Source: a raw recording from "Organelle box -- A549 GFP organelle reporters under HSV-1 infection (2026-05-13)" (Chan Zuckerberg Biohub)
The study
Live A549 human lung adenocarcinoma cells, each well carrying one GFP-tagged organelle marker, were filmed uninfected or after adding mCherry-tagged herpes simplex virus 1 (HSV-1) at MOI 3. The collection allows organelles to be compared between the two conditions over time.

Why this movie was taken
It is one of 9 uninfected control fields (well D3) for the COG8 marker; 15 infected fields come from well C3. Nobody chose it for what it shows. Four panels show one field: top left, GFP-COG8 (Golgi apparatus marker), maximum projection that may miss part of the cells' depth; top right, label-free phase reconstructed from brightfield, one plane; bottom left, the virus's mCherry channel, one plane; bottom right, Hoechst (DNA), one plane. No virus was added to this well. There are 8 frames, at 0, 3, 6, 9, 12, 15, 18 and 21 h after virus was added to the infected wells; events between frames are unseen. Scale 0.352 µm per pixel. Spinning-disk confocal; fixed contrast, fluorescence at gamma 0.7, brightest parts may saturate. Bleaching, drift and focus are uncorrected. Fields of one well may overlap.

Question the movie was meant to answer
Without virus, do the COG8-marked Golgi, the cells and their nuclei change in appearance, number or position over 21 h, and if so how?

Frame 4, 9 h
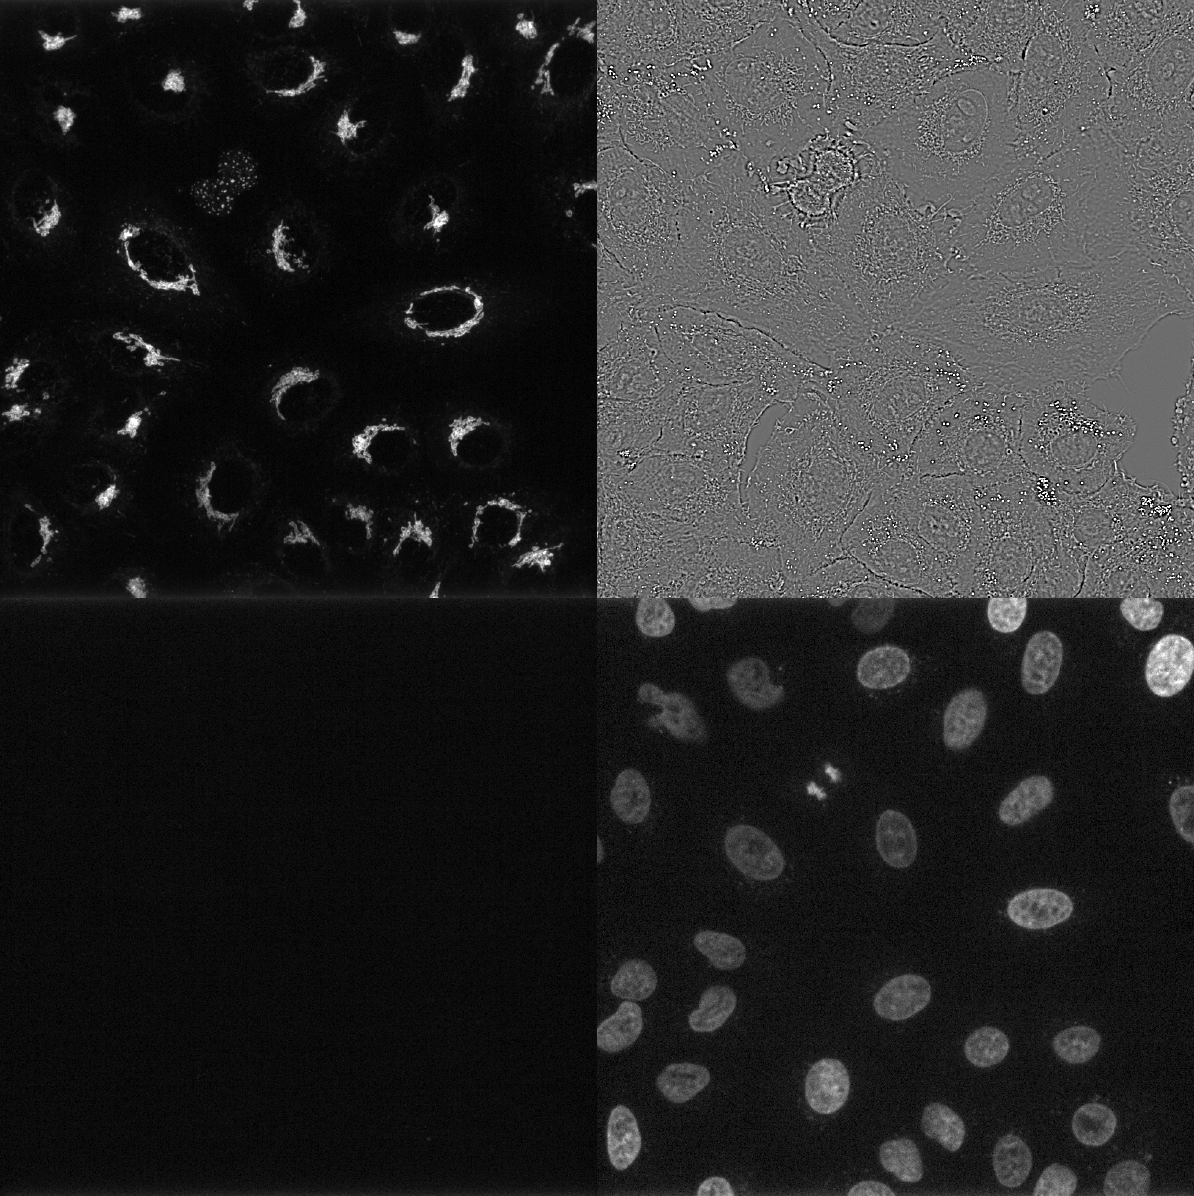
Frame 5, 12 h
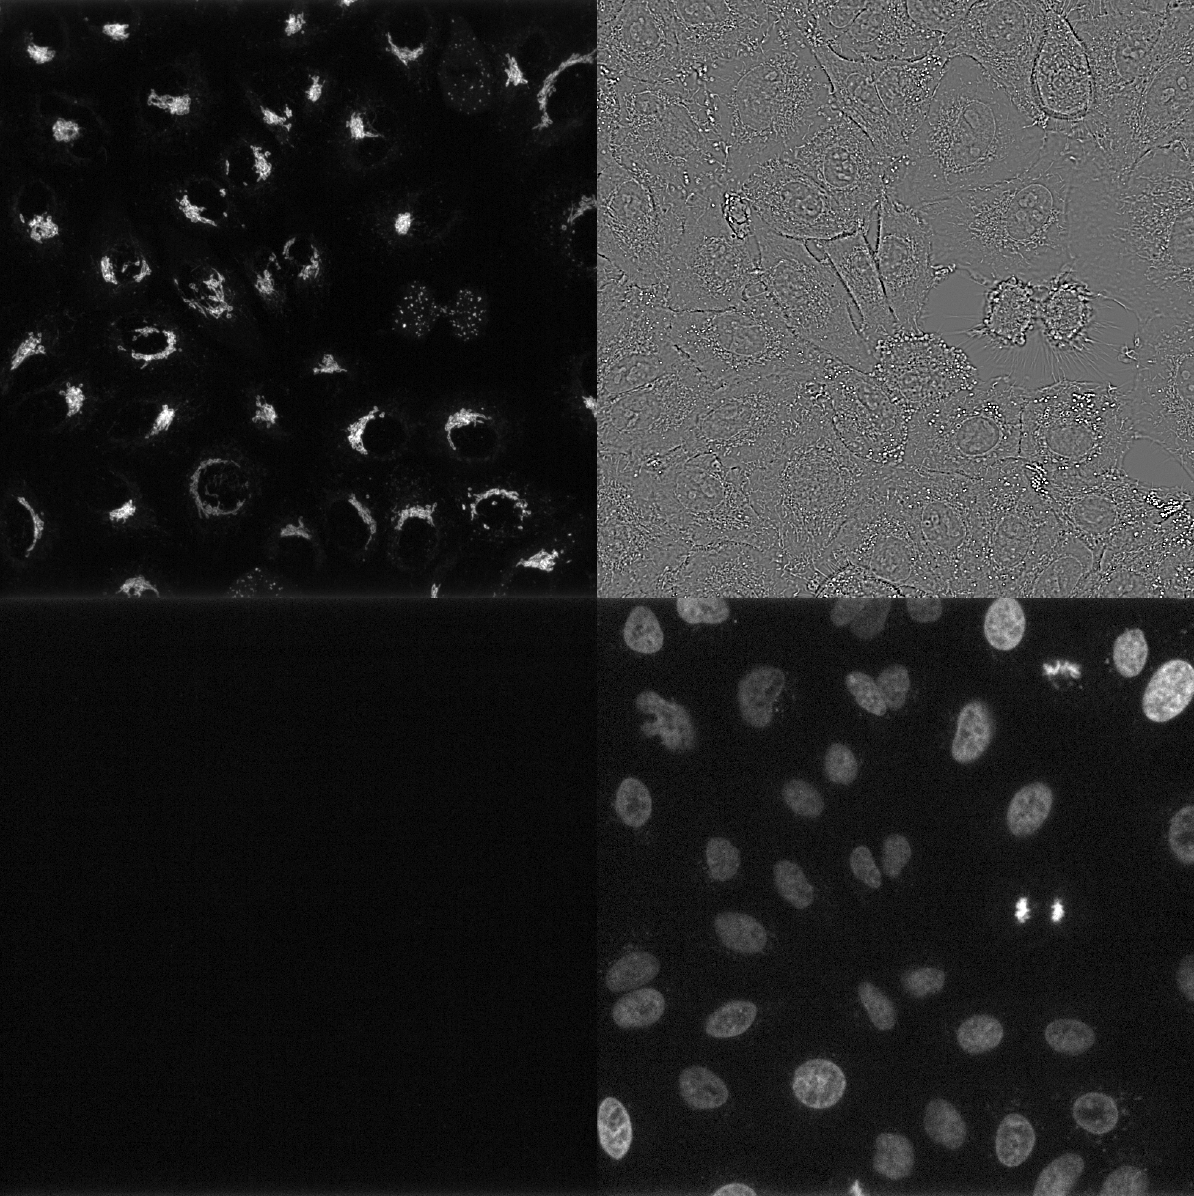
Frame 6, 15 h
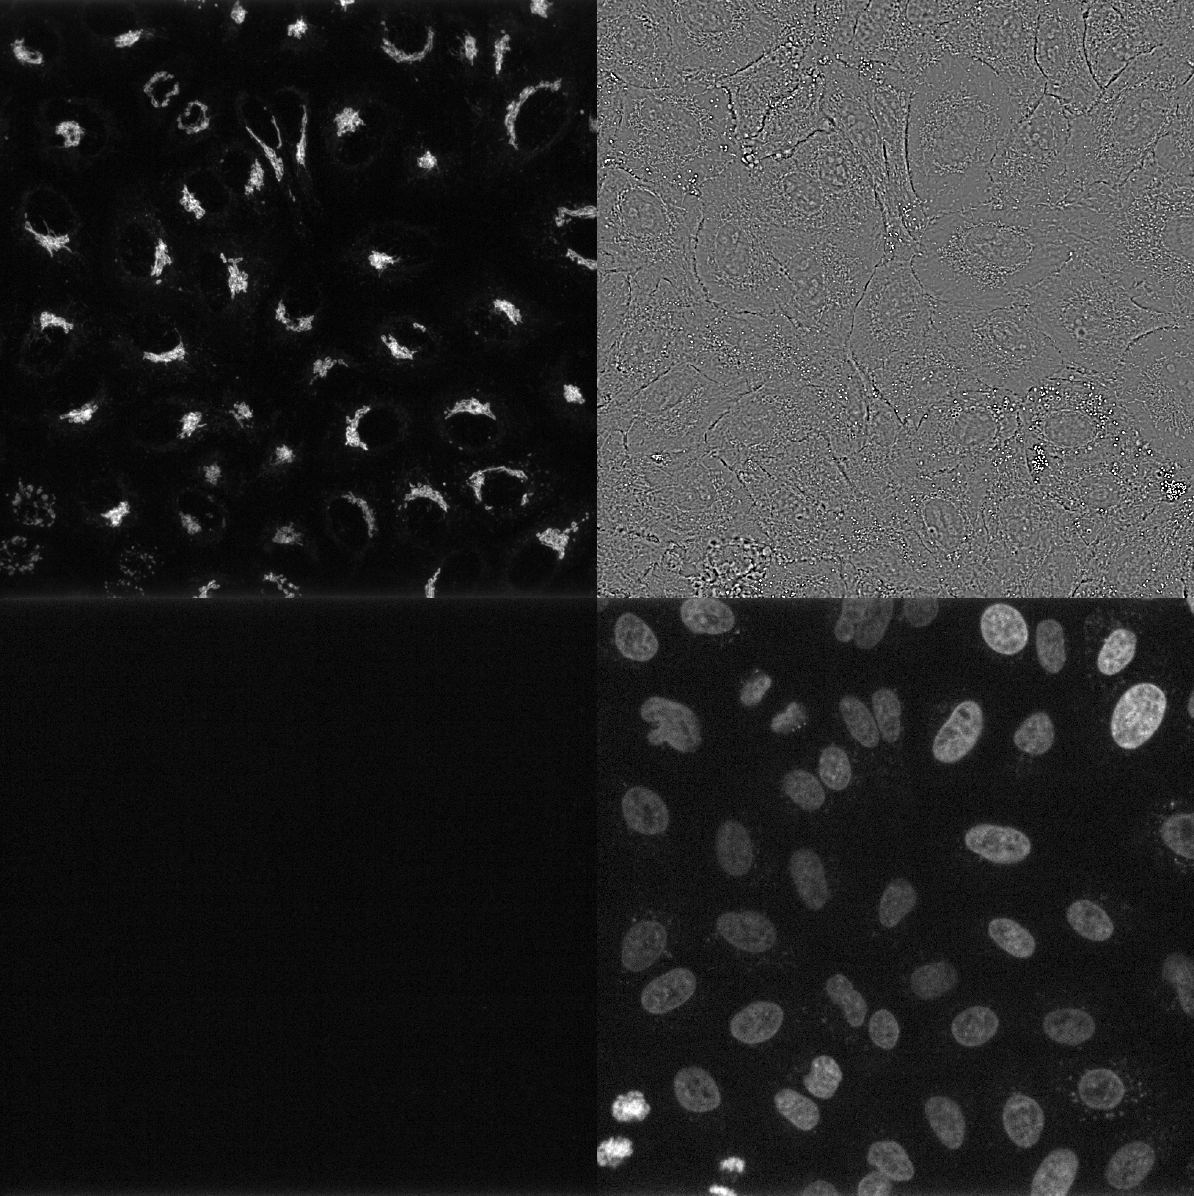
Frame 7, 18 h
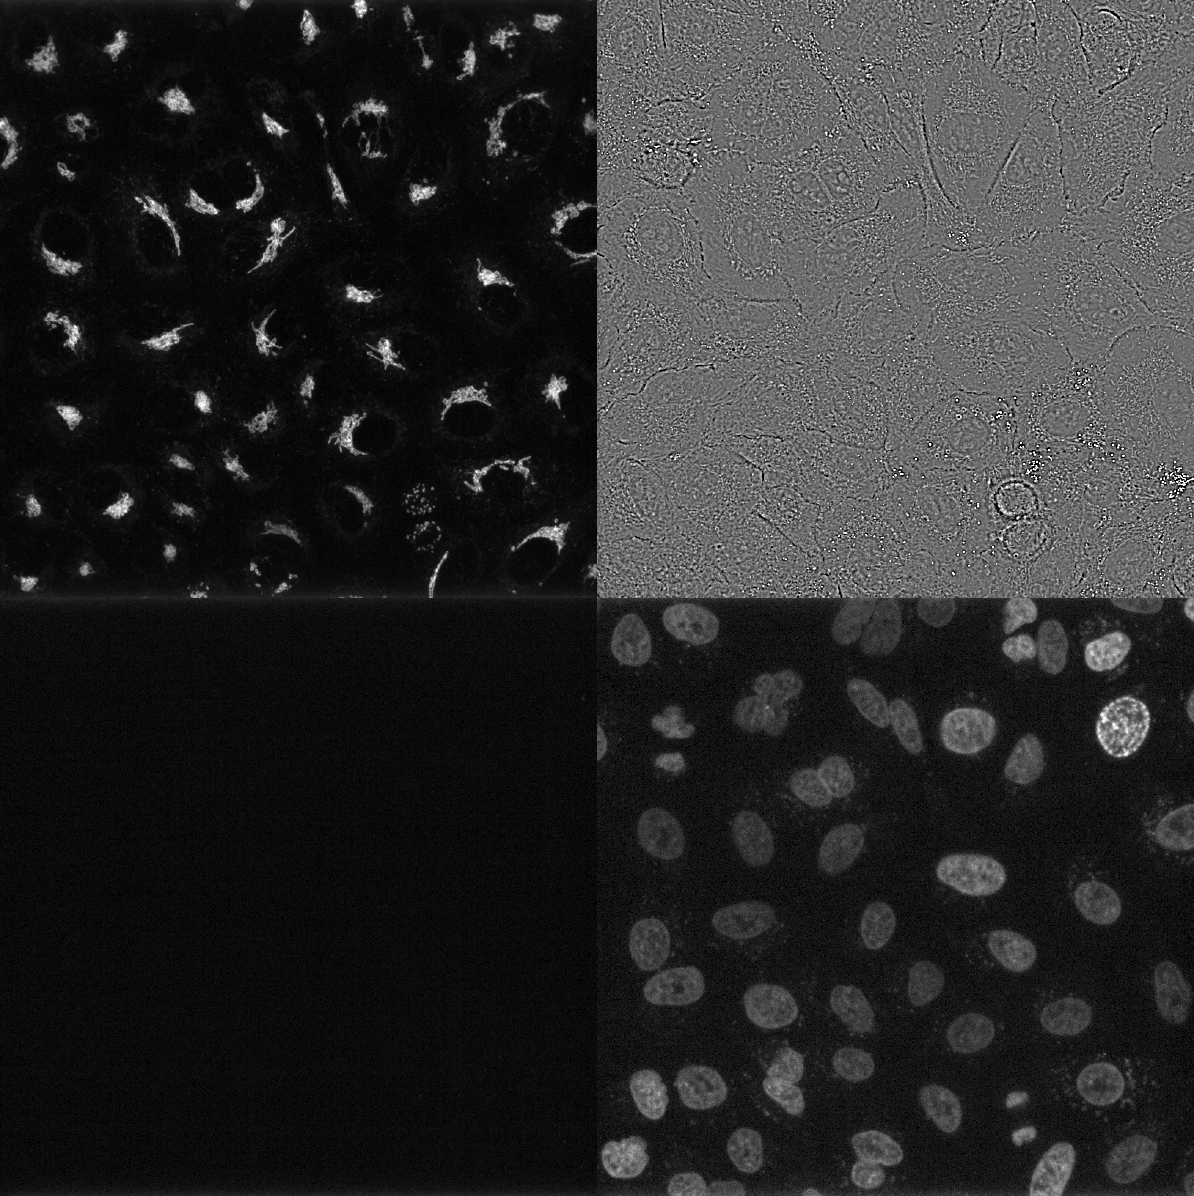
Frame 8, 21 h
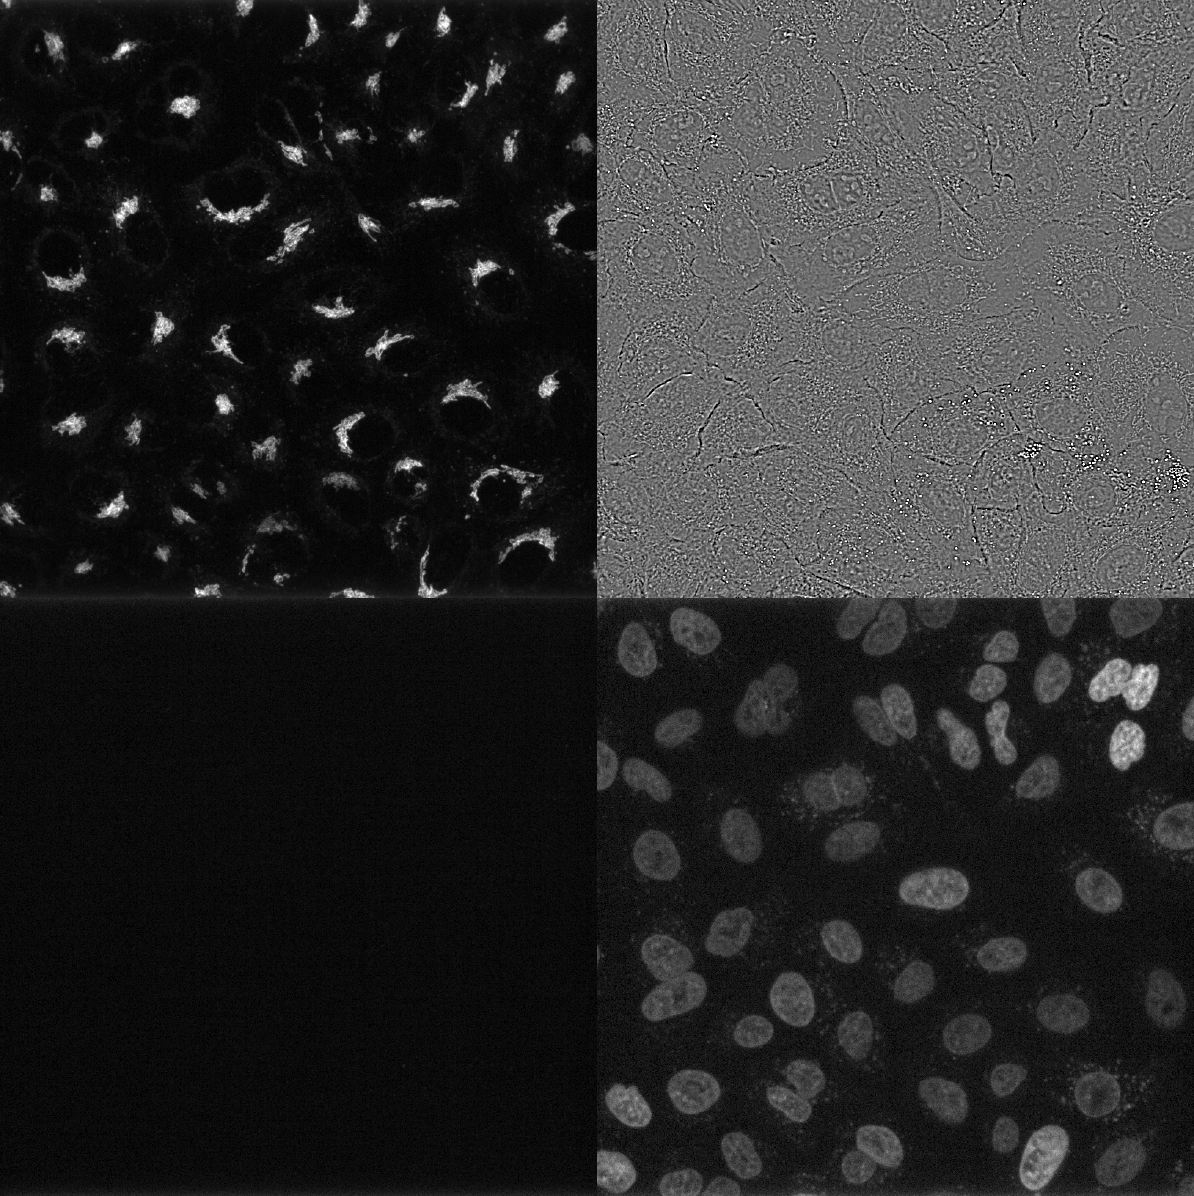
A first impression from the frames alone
Hoechst-positive cytoplasmic specks multiply late in uninfected cells and load neighbouring cells unequally. Frames: a few specks surround lower-right nuclei from early on. Detected specks stay at about 25-50 through 12 h, then rise to about 120, 210 and 290 at 15, 18 and 21 h, faster than nuclei increase. Some cells carry dense halos, while others, such as the large central interphase cell, have few. The notes found no COG8 enrichment at the specks, which argues against simple bleed-through from the Golgi. Known: Hoechst can mark mitochondrial DNA, cytoplasmic DNA and mycoplasma, and weakly basic dyes can collect in acidic organelles. Inference: this is either progressive dye sequestration or a real cytoplasmic DNA load. Either would matter because this well is the baseline for infected cells.

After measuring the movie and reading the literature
Blue-channel granules build up in uninfected cells
In all four filmed fields of one uninfected well, small granules seen in the blue DNA-dye channel became several times commoner per cell over 21 hours, and because they also glow very faintly red on average, stray DNA alone does not explain them.

The tests that would settle identity (no-Hoechst well, lysosome and mitochondrial markers, anti-DNA, mycoplasma PCR, Hoechst z-stack) cannot be run on these files. What can be said is narrower.

Seen: Hoechst-channel specks gather around nuclei and become commoner. In the main field perinuclear detections go from 17 at 0 h to 54 at 12 h and 257 at 21 h, while nuclei go from 20 to 57. After removing noise and camera pattern, this is about 0.8-0.9 per nucleus from 3 to 12 h and 3.5 at 21 h. The rise appears in 4 of 4 uninfected fields, all from one well and two overlapping. Planted bright specks are recovered at every time tested, and counts do not follow nuclear sharpness in the main movie. Loads vary between cells 2.7-6.2 times more than Poisson at 21 h.

What they are: the first reader weighed dye sequestration against cytoplasmic DNA, and reported no COG8-channel enrichment. Channel misregistration hid that one; with the offset corrected, off-Golgi specks have a small GFP-channel excess. GFP is a maximum projection, so that overlap could join different depths. The mCherry channel is one plane, like Hoechst, and is the better test. Specks exceed matched neighbouring points in 32 of 32 field-frames (2,771 specks), while brighter chromatin texture and Golgi maxima give essentially none. So the red signal is neither DNA-bound Hoechst nor GFP bleeding through. This holds for the average only: 15% of specks individually exceed the control 95th percentile, and the signal is about 0.1 grey unit. The rest may be dimmer examples or another structure, such as nucleoids.

Could processing have made it? Averaging cannot create a same-frame excess that vanishes 9 h away. Camera fixed pattern could and did create a false correlation, but was removed with patterns from the other movies. Gamma, 8-bit compression and downsizing limit intensity values and may hide dim specks. A focal shift within the cells is not excluded.

Best reading, about 60%: lysosome-like granules with autofluorescent residue, trapped dye, or both. Lysosomal identity, and light, dye or crowding as the cause, are inferred. Against it: signal per granule does not grow, phase coincidence is weak, and dividing cells should dilute lipofuscin.

Two of two infected fields lack the late rise, but this is one well against one well.

The record does not mention the specks. Lipofuscin-like granules in cultured cells are known, as is Hoechst's change under acid or UV. What remains is a caution: extranuclear Hoechst signal in this archive should not be read as DNA without a no-dye control.

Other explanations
1. Mitochondrial nucleoids or other cytoplasmic DNA, about 20% as main cause, and likely present as a part. For: small perinuclear puncta in a DNA-dye channel; 85% of specks are not individually red. Against: average same-frame red signal that DNA-bound dye does not give here. Only about 3-4 net detections per nucleus in one plane, whereas HeLa cells hold 490-982 nucleoids, though one plane and a high threshold would miss most.
2. COG8-positive vesicles holding dye, or cytoplasmic GFP degradation sites, about 8%. Hoechst at independently found GFP puncta rises from about 0 (0 h) to 0.85 (21 h; shifted control -0.17 to 0.08). Simple COG8 bleed-through is unlikely: Golgi areas are only 2-2.7 units brighter in Hoechst despite very bright GFP.
3. Taken-up debris, about 5%: granular phase debris lies lower right early on. It could also end in lysosomes. Not tested.
4. Mycoplasma, about 3%. Away from cells there are 35 detections against 4 noise ones in about 1.28 million px over four fields, far below the perinuclear density; but cell-attached organisms would not be caught and little empty area is left late.
5. Focal-plane change, noise or fixed pattern as the whole cause of the rise, about 4%. Fixed pattern is real (Hoechst and mCherry correlate even across frames and in empty background), but the rise and the red excess survive its removal.

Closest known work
Nearest opened: PMC10740933 (passages), a review saying that lipofuscin granules arise from incomplete lysosomal digestion, that such material forms in cultured cells when lysosomes or autophagy are inhibited, and faster under oxidative stress. Same: autofluorescent granules gathering in cells. Differs: retina-centred, no A549, no Hoechst, mostly non-dividing cells; it says division dilutes lipofuscin, which speaks somewhat against pure lipofuscin in these dividing cells.
PMC4246133 (passages opened): Hoechst 33258 gains a green-emitting form in acid (pH 0.5-3) or UV. Differs: fixed cells; the green form needs acidity below lysosomal pH; red emission not seen in the passages read.
PMC5595809 (passages opened): live mitochondrial nucleoids by SYBR Green.
PMC11468280 and PMC6123973 (passages opened): long Hoechst imaging and its toxicity; no granules in the passages read.
PMC12407279 (passages opened): imaging raises autofluorescence in chicken tissue.
PMC11623935 (opened, no match for Hoechst): weak-base drugs in lysosomes.
PMC6392149, PMC5590147 (abstracts only): Hoechst photoconversion; drug trapping in lung cancer lysosomes.
Left as new: only the time course in A549 cells in this archive.

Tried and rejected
An unregistered GFP test suggested no enrichment; it failed because of the 2,1 px channel offset (corrected in 23, 29). Whole-cytoplasm Hoechst-mCherry correlation looked like proof but is mostly camera fixed pattern. A low threshold (2.5) mainly counted noise. No consistent link of load with nuclear Hoechst (rho -0.35, p 0.04 in D_3_2 only) or nuclear area. Brightness per detected speck does not rise (7.3-7.8), though thresholding limits that test. In-frame GFP peaks were below z 2 in several early windows and in some late ones before pattern removal. The earlier claim that 'most' specks are multichannel granules is dropped: 15% are individually above the control 95th percentile.

